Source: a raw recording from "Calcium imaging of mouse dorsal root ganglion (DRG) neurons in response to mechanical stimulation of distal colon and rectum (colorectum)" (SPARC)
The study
The authors keep DRGs connected to the colorectum ex vivo and image VGLUT2 sensory neurons expressing GCaMP6f (brighter when calcium rises) during distension, mucosal shear and chemical stimuli, to characterize colorectal afferents and where they lie among ganglia.

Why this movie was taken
It is one of many recordings across ganglia, mice and stimuli, not chosen for its content. It shows the L2 ganglion of a male mouse, 18.1 weeks, zymosan group. The stimulus, read from the file name, is fluid flow along the colorectal lining (mucosal shear; 20-30 ml/min in the dataset description). Onset times are not recorded. Widefield. Top: fluorescence, reduced in size. Bottom: the same field, aligned, each spot's rise over baseline relative to its surroundings (black none, white 5%), lightly smoothed in space and time. It hides field-wide changes; focus shifts, movement or debris can also light it up, and rings or crescents are probably dust. 175 frames, about 35 s (timed from this mouse's other recordings); one frame in 12 was kept, so brief events can be missed. Scale unknown. Only a small share of a ganglion's neurons serve the colon.

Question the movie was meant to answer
Do any neurons in this ganglion change their calcium signal during mucosal shear, and if so which and when?

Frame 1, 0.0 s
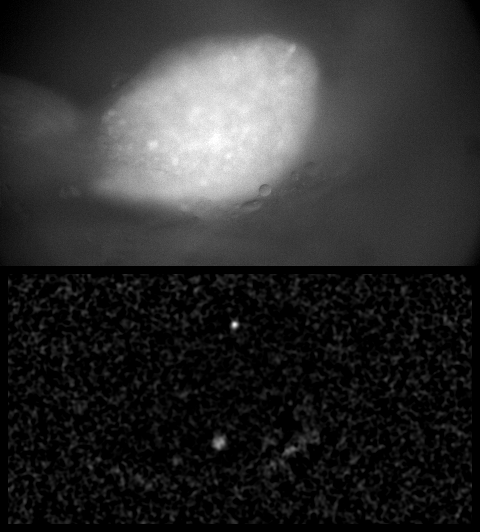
The L2 ganglion holds the cell bodies of sensory neurons, each sending one axon branch to the periphery and another to the spinal cord. A small minority innervate the colorectum. In colonic afferents generally, flow across the mucosa deforms the endings, opens mechanically gated channels and can trigger spikes. When spikes reach the soma, calcium enters through voltage-gated channels and GCaMP6f brightens, typically rising within tens to hundreds of milliseconds and decaying more slowly. The experiment asks which somata do this during shear; zymosan, used to inflame the colon and sensitize its afferents, could make such responses likelier.

The ganglion now glows throughout, with a few brighter somata over a haze of out-of-focus cells. This resting fluorescence reflects expression and cell density as much as calcium, so it does not identify active neurons. Two compact sites within the ganglion already stand above their own baseline: a small one near its upper margin and a broader, soma-like one near its lower margin. They are probably neurons with raised calcium, from ongoing firing or a stimulus already under way; a single frame cannot separate these, or exclude focus drift. The diffuse streak along the lower margin lies beside loose debris and is more likely movement than firing.

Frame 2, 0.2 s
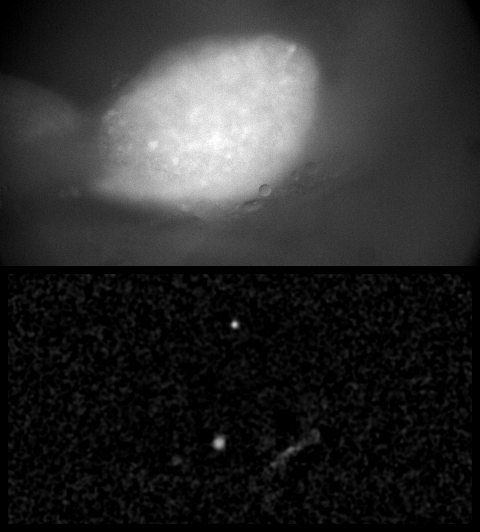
The two active-looking sites hold their raised signal, so neither was a flicker lasting a single frame. The broader one near the lower margin keeps its place and rounded outline, as expected if calcium fills a whole soma. The smaller one near the upper margin is at most slightly dimmer, too little to call a decay. A fifth of a second is short compared with the clearance of calcium from a large sensory soma, so this persistence fits either continued firing or the tail of an earlier burst. It does not show that shear has begun.

A much fainter spot recurs beside the lower soma-like site, toward the tapered end of the ganglion. It could be a weakly active or deeper neuron, but it lies close to the edge and its debris, so it remains doubtful. The streak now follows the ganglion's margin more clearly, which strengthens the case for slight tissue movement there. No additional neuron has clearly switched on.

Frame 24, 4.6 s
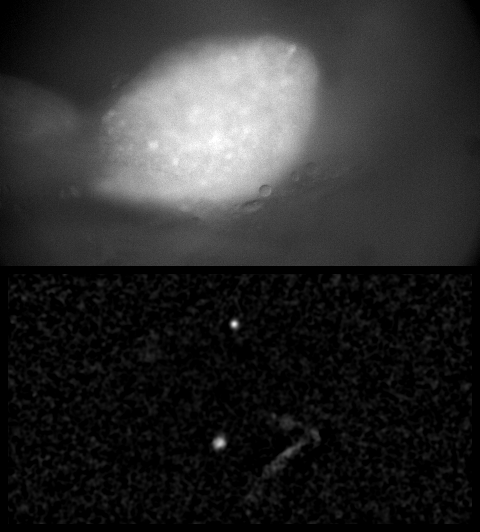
The two active-looking neurons keep calcium above their own baseline for more than four seconds, and the small one near the upper margin renews its rise. Its signal sags by roughly a quarter over the first second and a half, then climbs by 2.6 s to above where it began and stays up. GCaMP6f signals in sensory somata usually fall clearly within a few seconds of a burst, so the tail of one earlier burst is now less likely. Repeated firing that keeps reopening calcium channels would fit better, with the dip and recovery as a change in firing rate. The lower soma dips slightly at the same time and then gains about a third by 4.6 s, so a small focus change shared by both could contribute. Nothing here marks the start of shear.

The doubtful spot toward the tapered end has faded, so it was probably noise or movement. Faint patches between the lower soma and the margin come and go in different places while the marginal streak persists and lengthens, which suggests shifting tissue. The newest patch, appearing at 4.2 s on the side toward the blunt end, is too recent to judge.

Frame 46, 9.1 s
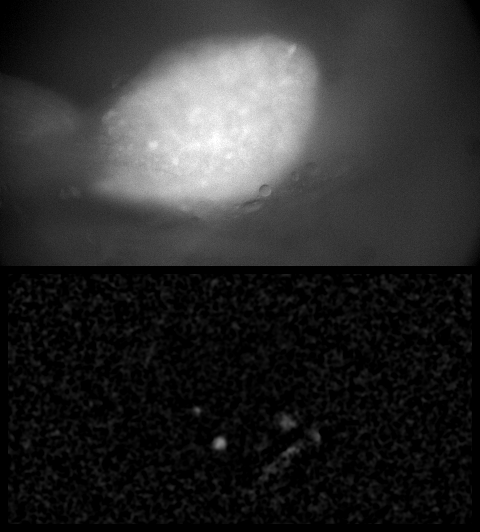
The small neuron near the upper margin has probably stopped firing, or nearly so, and is clearing its calcium. Its signal starts to fall just after 4.6 s, is faint by 6.8 s and is lost in the background by about 9 s. Pumps and exchangers remove calcium from a soma over seconds once its channels close, so this course fits. The lower soma keeps its plateau to about 6 s and has lost only about a quarter by 9.1 s, so a focus shift shared by both is unlikely to explain the loss; its slower decline suggests continued firing or slower clearance.

One patch between the lower soma and the margin now keeps its place, strengthening to 6.6 s, losing about two thirds by 8.2 s, then starting to recover. It could be a deeper, blurred neuron whose firing waxes and wanes, although the nearby marginal streak keeps movement possible. A very small spot at its edge, toward the centre, lights weakly at about 7.0–7.6 s.

Another compact spot, nearer the centre and several cell widths from the lower soma, rises from about 7.6 s, peaks at 8.6 s and is already weaker at 9.1 s, as a short spike burst would produce. These staggered changes do not reveal a shear onset.

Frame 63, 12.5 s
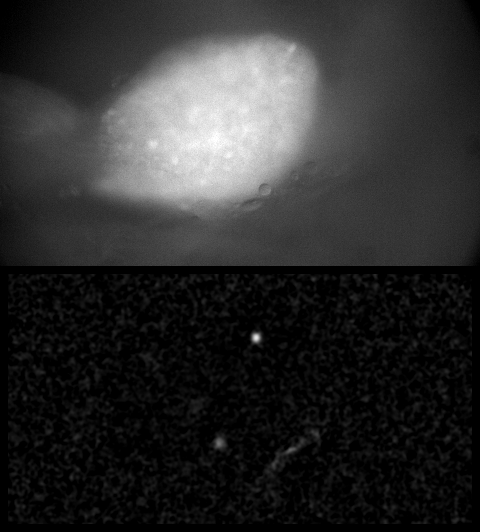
A neuron near the ganglion's upper margin fires strongly. Its calcium is barely above background at 11.1 s, clear by 11.9 s and the highest in the field at 12.5 s. A climb spread over about a second suggests calcium adding up across a train of spikes, although temporal smoothing may stretch it. It lies about three cell widths from the small upper neuron that had faded, whose own place stays dark, so this is a second cell. Its compact, isolated rise, while other sites fall, argues against a focus shift.

The patch between the lower soma and the margin becomes rounder and brighter at 9.7–10.3 s, then decays and is lost by 12.3 s. This is its second rise in the same place, and the marginal streak persists meanwhile, which favours a neuron over movement. The lower soma recovers slightly until about 10.9 s, then dims noticeably by 12.5 s, as if its firing is slowing. The compact spot nearer the centre fades smoothly and is lost by 10.7 s, so its whole rise and fall took about three seconds, consistent with a brief burst in another neuron.

This staggered timing could reflect spontaneous firing or different responses to shear.

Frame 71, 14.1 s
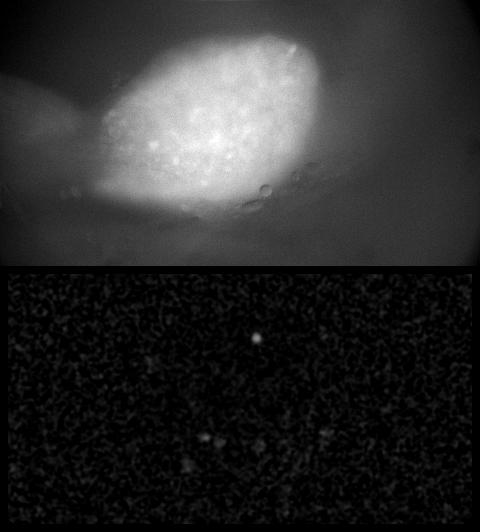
The neuron near the upper margin has passed its peak and is clearing calcium. Its signal is highest at 12.5–12.7 s, then falls but stays the strongest in the field at 14.1 s. Entry through its channels has probably slowed after a short train of spikes, leaving pumps and exchangers to restore the resting level over seconds.

The lower soma keeps fading and is now faint. The marginal streak breaks up over the same interval, as if the tissue has settled back. Because both had persisted since the start, focus or position may have contributed to the long plateau I attributed to continued firing.

Right beside that soma, toward the tapered end, a compact spot emerges from about 13.5 s and keeps strengthening to 14.1 s. It is probably a second neuron starting to fire. It is not the cell nearer the centre that was active at 8–9 s, which lies about three cell widths away. Other faint patches are too weak or too near the margin to call. No coordinated onset suggests when shear acts.

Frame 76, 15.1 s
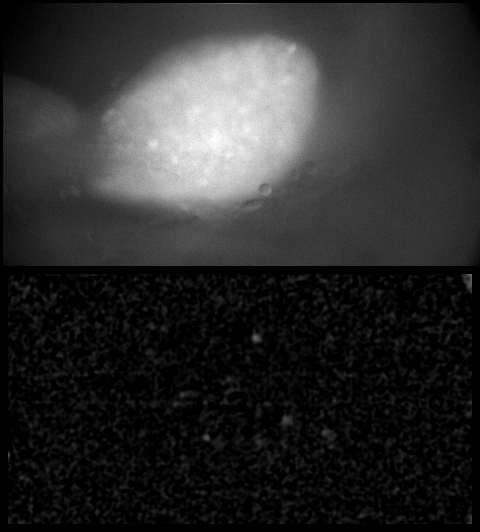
The neuron near the upper margin keeps clearing calcium. Its signal falls throughout the second but is still the highest in the ganglion at 15.1 s, a decay of several seconds that fits slow extrusion from a soma after a spike train. The lower soma is down to roughly a seventh of its plateau and barely visible by 14.9 s, so whatever held its calcium up since the start has nearly ended. Its small neighbour outlasts it, peaking at 14.3–14.9 s and then weakening, which supports a separate cell with a brief, modest calcium rise.

The ganglion itself now moves. From about 14.3 s its image shifts, the margin debris blurs, and by 15.1 s faint arcs outline the bright central somata, as displacement or defocus would produce. A soft spot returns near the margin, on the side away from the tapered end, exactly where the deeper patch had been active until 12 s. Its timing with the movement leaves doubtful whether that cell fires again, and another spot lies among debris. Flow starting in the colorectum could tug the attached tissue, but that is a guess; no group of neurons switches on with the movement.

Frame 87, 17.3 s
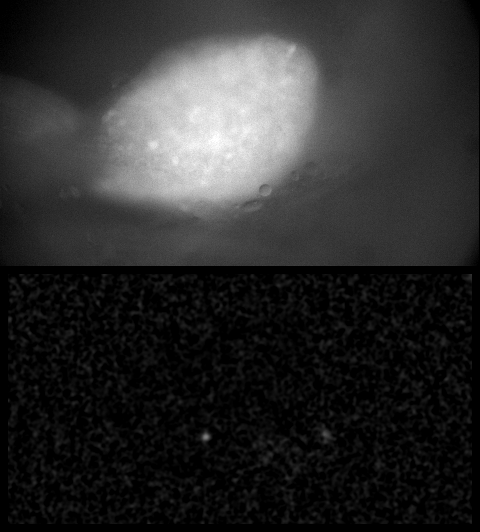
The small neuron beside the lower soma fires again, and this time the onset is abrupt. Its calcium lingers at about a third of its earlier height until 15.9 s, reaches background at 16.3–16.7 s, then climbs from 16.9 s and by 17.3 s is the strongest signal in the field, at the same place as before. So steep a rise suggests a burst of spikes opening calcium channels in quick succession, and it has not yet peaked. Its recurrence, after the tissue has largely settled, strengthens the case for a real neuron.

The neuron near the upper margin finishes clearing its calcium and is almost lost by 17.3 s. It dips at 15.5 s and partly recovers by 15.9–16.1 s, which could be a few extra spikes, but the ganglion is displaced just then, so movement may explain it.

The arcs around the central somata fade by 16.9 s, and the soft spot near the margin fades with them, so movement probably relit it this time. The spot among debris persists and remains unconvincing as a cell. A single neuron firing does not mark shear onset.

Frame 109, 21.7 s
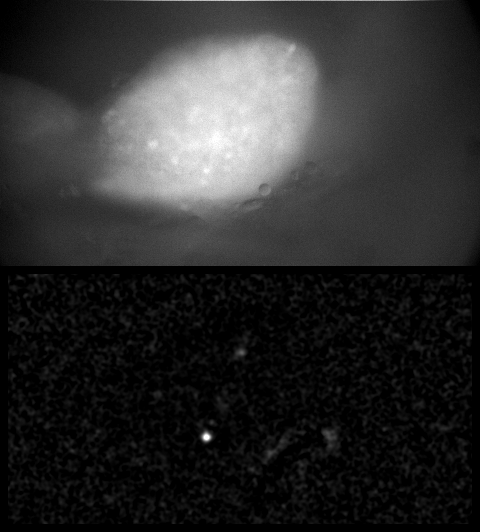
The small neuron beside the lower soma has gone from a brief rise to strong, sustained calcium elevation. Its signal climbs from 16.9 s to about 18.7 s, then stays at or near the display's 5% ceiling through 21.7 s, and its soma now also stands out in the plain fluorescence. There its brightness gains little after about 20 s, at roughly 9% above its level before firing, so calcium has probably levelled off, although the brightest part nears the limit of that image too. More than four seconds without visible decay points to repeated spikes that keep calcium channels opening about as fast as pumps can clear the load. Its compact shape, fixed place and quiet neighbours argue against focus shift.

This makes it the best candidate so far for a shear-driven afferent, although its weaker earlier rise leaves spontaneous firing possible.

A faint spot in the upper half of the ganglion rises from about 21.1 s and is distinct at 21.7 s, perhaps another neuron starting to fire. It lies between, but apart from, the places of the other cells seen there. The streak and patch beside the marginal debris keep changing shape, as tissue or debris movement would produce.

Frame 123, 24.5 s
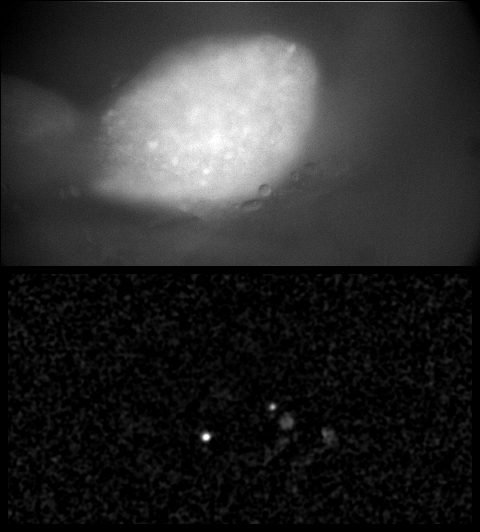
A second neuron probably starts firing while the small neuron beside the lower soma stays strongly active. The newcomer lies toward the blunt end of the ganglion, inside the margin: its calcium is just detectable at 23.7–23.9 s, clear by 24.3 s and still climbing at 24.5 s, as expected if spikes have begun to open calcium channels. Its compact outline favours a soma over tissue shift, though more time points are needed to confirm it. The sustained neuron remains near the display ceiling about six seconds after its climb, which strengthens the case for continued firing.

Beside the newcomer, closer to the margin, a soft patch emerges from 22.7 s and becomes rounder by 24.5 s while the marginal streak weakens. It occupies the same place as the patch that rose twice between 4 and 12 s, so it is probably the same deeper, blurred neuron becoming active again, although the shifting edge keeps movement possible.

The faint spot in the upper half has almost faded by 23.5 s, so any firing there was brief. Two neurons active together would suit shear, but their onsets are some seven seconds apart, so a common trigger is unproven.

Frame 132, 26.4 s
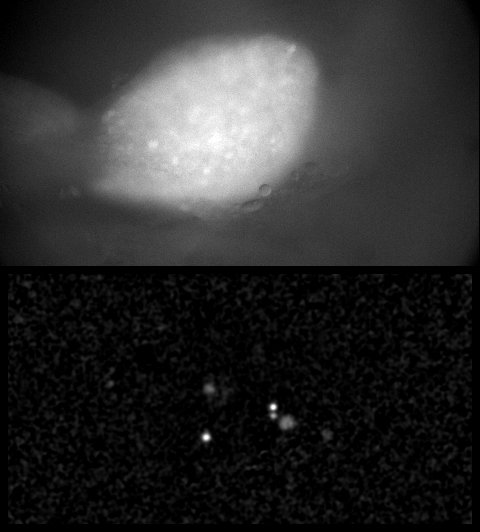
Several sites now become active within about two seconds, the closest grouping of onsets so far. The newcomer toward the blunt end is confirmed: its calcium climbs quickly by 24.9 s, stays high through 26.4 s, and its soma now shows in the plain fluorescence. A smaller neighbour, almost touching it, is faint at 25.7 s and distinct by 26.1 s; its separate peak argues against scattered light. It sits where a very small spot lit weakly near 7 s. The deeper patch nearer the margin strengthens until about 25.9 s and holds while the streak fades, which supports a neuron over tissue shift. The sustained neuron beside the lower soma stays near the ceiling.

A diffuse spot near the ganglion's centre and a faint one at the tapered end both appear at 25.3–25.7 s and persist. The tissue makes a small shift at just that time and thin arcs mark the margin at 26.1 s, so although the central one could be an out-of-focus neuron, both need caution.

Shared shear input could recruit these cells at different thresholds. Colonic inflammation increases gap-junction coupling among satellite glia in mouse DRG [PMC4602093], which might link the touching pair, but neither mechanism is shown here.

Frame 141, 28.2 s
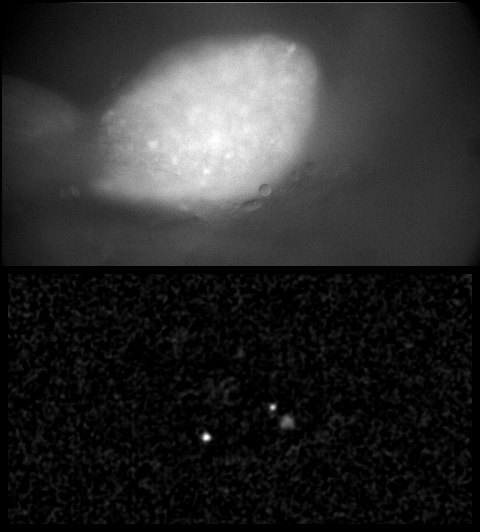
The recent group of active neurons is breaking up, with each cell clearing calcium on its own schedule. The neuron toward the blunt end falls from about 27.0 s to roughly 60% of its height by 28.2 s, and its touching neighbour sinks into the background. Both have probably slowed or stopped firing after short bursts. The deeper patch beside them dims only slightly, and the small neuron beside the lower soma stays near the ceiling more than nine seconds after its climb, so its firing outlasts theirs.

The spot near the centre sharpens into a compact, soma-like signal at 27.0–27.4 s, then disappears within about a second. That is faster than the other cells here, though GCaMP6f in colorectal DRG somata can resolve single spikes at up to 4 Hz [PMC6513768], so a brief burst could fade this quickly. However, the tissue shifts at about 27.4 s and faint arcs surround the central somata at 27.8–28.2 s. The spot thus both arrived and left with small movements, and its status as a neuron stays uncertain. The tapered-end spot strengthens until 27.0 s but has nearly vanished by 27.4 s, so movement at the edge is likelier than firing.

One persistent cell among briefer ones could reflect different adaptation to shear, or independent spontaneous firing.

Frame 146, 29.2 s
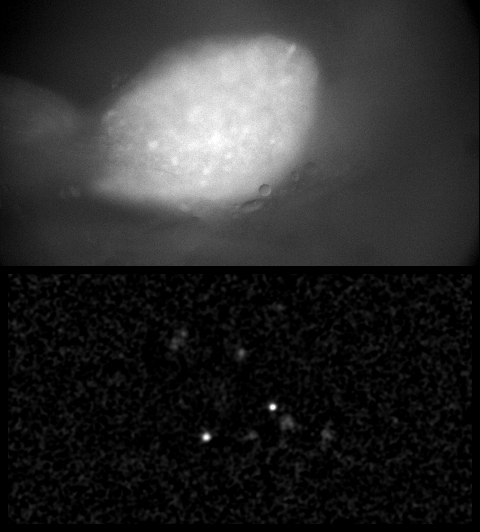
The neuron toward the blunt end starts firing again before it has cleared its calcium. Its signal climbs steadily from about 60% of its earlier height at 28.2 s to near the display ceiling by 29.2 s, as a renewed train of spikes would produce, so the earlier fall was a pause rather than the end of its activity. The deeper patch beside it keeps dimming, and its touching neighbour stays silent, which argues against a focus shift lifting this region or tight coupling within the pair. The neuron beside the lower soma remains near the ceiling, now over ten seconds after its climb.

Weaker signals emerge in the upper half: a compact spot and, toward the tapered end, a close pair, all visible from 28.4 s and holding. The compact spot is in the same place as the one that rose and fell at about 21–24 s, which favours a modestly active neuron. The pair has no such history, and small tissue shifts at 28.4–28.8 s could contribute to it. Between the two strong cells, nearer the margin, a further spot is just emerging at 29.0–29.2 s. A patch among the marginal debris is probably movement. Repeated bursts in one cell could reflect continuing shear or intrinsic rhythmic firing.

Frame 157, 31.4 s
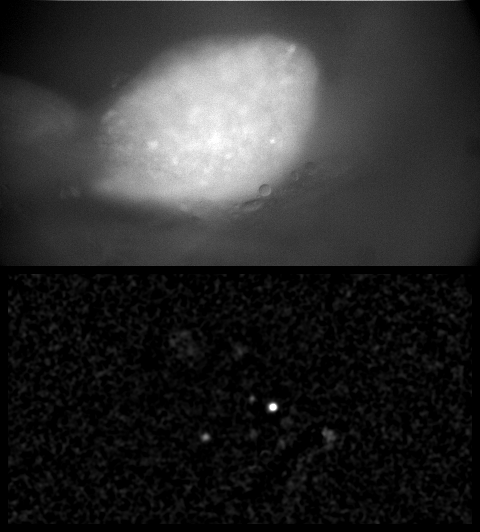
The small neuron beside the lower soma finally stops, or sharply slows, its firing after about twelve seconds of raised calcium. Its signal declines smoothly from 29.2 s to less than half by 31.4 s, and its soma fades in the plain fluorescence, as pumps clear calcium no longer being replenished. The neuron toward the blunt end does the opposite: the rise display sits at its ceiling, but in the plain fluorescence its soma keeps brightening until about 31 s, to roughly 13% above rest, clearly more than in its first rise. Its renewed firing is therefore the stronger of the two. These opposite courses argue against a shared focus shift and against one common drive switching off.

A compact spot between these two cells, nearer the margin, strengthens until 29.6 s, holds to about 30.4 s and is nearly gone by 31.4 s, perhaps a brief burst in another neuron. The deeper patch beside the blunt-end neuron briefly recovers, then fades. A small spot near the upper margin is lit only from about 29 to 31 s and cannot be assigned.

The upper pair sharpens to 30.2 s, then spreads into a diffuse patch as the marginal streak returns, so movement or defocus now weakens its case as two neurons. A faint new spot near the blunt-end neuron at 30.8–31.4 s needs confirmation.

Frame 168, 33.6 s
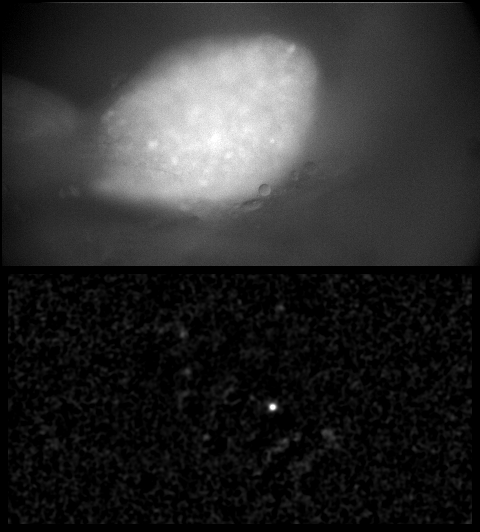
The neuron toward the blunt end is slowing its firing and starting to clear calcium. The rise display stays at its ceiling until about 33.2 s, but the plain fluorescence shows its soma holding near 13% above rest until about 32.4 s and then falling by nearly 40% by 33.6 s. It still holds the highest calcium rise in the ganglion. The small neuron beside the lower soma is almost back to baseline, about four seconds after its decline began, with no sign of renewed firing.

The faint spot beside the blunt-end neuron keeps its place until 33.2 s and then fades, which favours a weakly active neighbour. The spot between the two main cells recovers clearly at 32.0–32.2 s before fading, probably a second short burst in the same cell.

The ganglion shifts again at about 33.4–33.8 s, and arcs return around central somata, so most small spots newly visible in the upper half may be movement. One exception, toward the tapered end where one of the earlier pair lay, already rises from 33.0 s, before the shift. The loss of activity is staggered and does not mark an end to shear.

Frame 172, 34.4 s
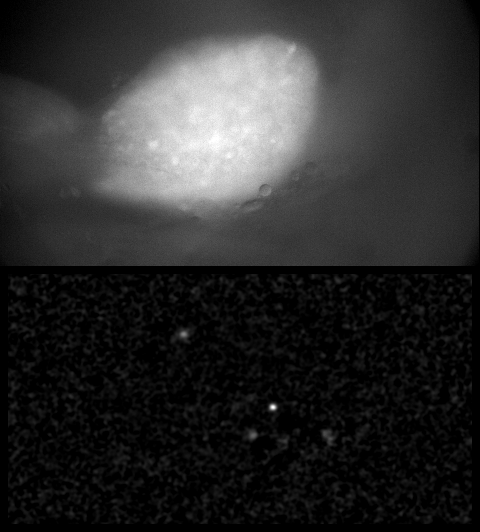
A neuron in the ganglion's upper half probably becomes active as the blunt-end neuron continues to clear its calcium. The upper spot, faint at 33.0–33.6 s, is clearer by 34.0 s and holds its place through 34.4 s, while the arcs around the central somata and the other small spots fade. It began before the tissue shift and outlasts it, and it coincides with one member of the close pair seen at 28–31 s, so it looks like a soma after a modest, repeated spike burst, although a small remaining displacement is possible.

The blunt-end neuron's bright core shrinks further and its plain fluorescence is down to about half its peak, yet it stays the strongest signal, consistent with slow calcium extrusion after sustained firing.

Between that neuron and the lower margin, another spot returns at 34.2 s and strengthens by 34.4 s. It sits exactly where the spot between the two main cells rose at 29 and 32 s, so it is probably the same modestly active neuron firing a third time, even though the shifting margin streak lies nearby. The patch beside the debris lies outside the ganglion and is not a neuron.

Activity is still staggered, so independent firing remains as plausible as shear-driven firing.

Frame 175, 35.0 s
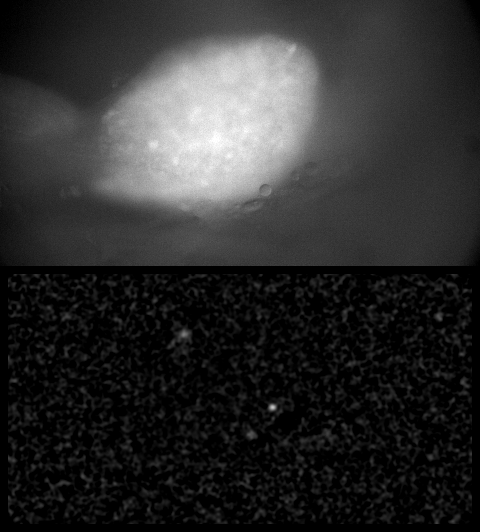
The blunt-end neuron keeps clearing calcium as the recording ends. Its signal shrinks and dims steadily, and its soma is now barely distinct in the plain fluorescence, yet it remains the strongest in the ganglion. Smooth decline without a new rise fits pumps and exchangers working after firing has slowed or stopped.

The spot between it and the lower margin holds its place while the marginal streak fades, then weakens slightly by 35.0 s. That makes a modestly active, perhaps deeper neuron likelier than edge movement. The upper spot also persists, but it spreads toward the tapered end without brightening, which weakens my reading of it as a single soma and leaves blur or slight displacement possible. The final frame is noisier, so faint new specks are not events.

Over the recording, a few neurons clearly changed their calcium, most strongly the one beside the lower soma and the blunt-end cell. Their staggered timing, with shear onset unknown, cannot separate mucosal responses from spontaneous firing.

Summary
DRG somata report spikes arriving from their peripheral endings: the spikes open calcium channels, GCaMP6f brightens, and pumps and exchangers then clear the load over seconds. Here a few L2 neurons did this one after another while most stayed quiet.

At 0.0 s two sites were already raised. The upper one faded by about 9 s. The lower soma held a plateau to about 11 s and was nearly gone by 14.9 s, although focus may have contributed. A second upper neuron, about three cell widths from the first, peaked at 12.5 s and decayed over several seconds.

A small neuron beside the lower soma rose weakly near 14 s, then strongly from 16.9 s to about 9% above rest, stayed high until about 29 s and was nearly at baseline by 33.6 s. The blunt-end neuron rose from about 23.7 s, fell to 60% by 28 s, rose again to about 13%, and was clearing calcium from 32.4 s to the end.

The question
Partly answered. Some neurons clearly changed their calcium: the second upper neuron around 12.5 s, the neuron beside the lower soma at 17–31 s, and the blunt-end neuron from 23.7 s to the end. All three were compact, fixed in place and followed independent courses, which argues against focus shift. Weaker or blurred sites are less certain; those near the centre and at the tapered end (25–28 s) appeared and left with small tissue shifts.

Whether shear drove any of them is not answered. Its onset is unrecorded, two sites were raised from the first frame, and onsets were staggered. Other shear recordings, one from this ganglion and two from saline mice, also show single cells active at different times, some from the first frame. In a distension recording of this ganglion, a weaker rise appears at the blunt-end neuron's matched position, so that cell may not be selective for shear. Tracing places mouse colorectal somata mainly in T13–L1 and L5–S1 [PMC6513768], which makes spontaneous firing or input from non-colonic tissue a serious alternative at L2.

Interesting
1. Two neurons had contrasting patterns: one stayed raised for about twelve seconds, the other paused and then rose higher. This could reflect slow versus rapid adaptation, or intrinsic bursting. The patterns are clear, their cause unknown. Repeat timed shear with no-flow controls, then block conduction in the colonic nerve; blocking the nerve with lidocaine has exposed spontaneous firing in inflamed-paw mice [PMC11017743].

2. Weaker sites recurred in exactly the same places: the deeper patch beside the blunt-end neuron (4–8, 8–12 and 22–31 s), the spot between the two main neurons (29, 32 and 34 s), and one upper spot (22 and 29 s). Repeated low-rate firing in deeper neurons is probable, with moderate confidence, since recurring movement could also relight fixed structures. Confocal imaging with a calcium-insensitive marker would test this.

3. A smaller neighbour touching the blunt-end neuron rose about two seconds after it, around 26 s, but stayed silent during its larger second rise, and its place lit weakly near 7 s when the blunt-end cell was silent. Independent firing is therefore likelier than coupling through satellite glia. Low confidence; stimulate one cell while imaging both, with and without gap-junction blockers.

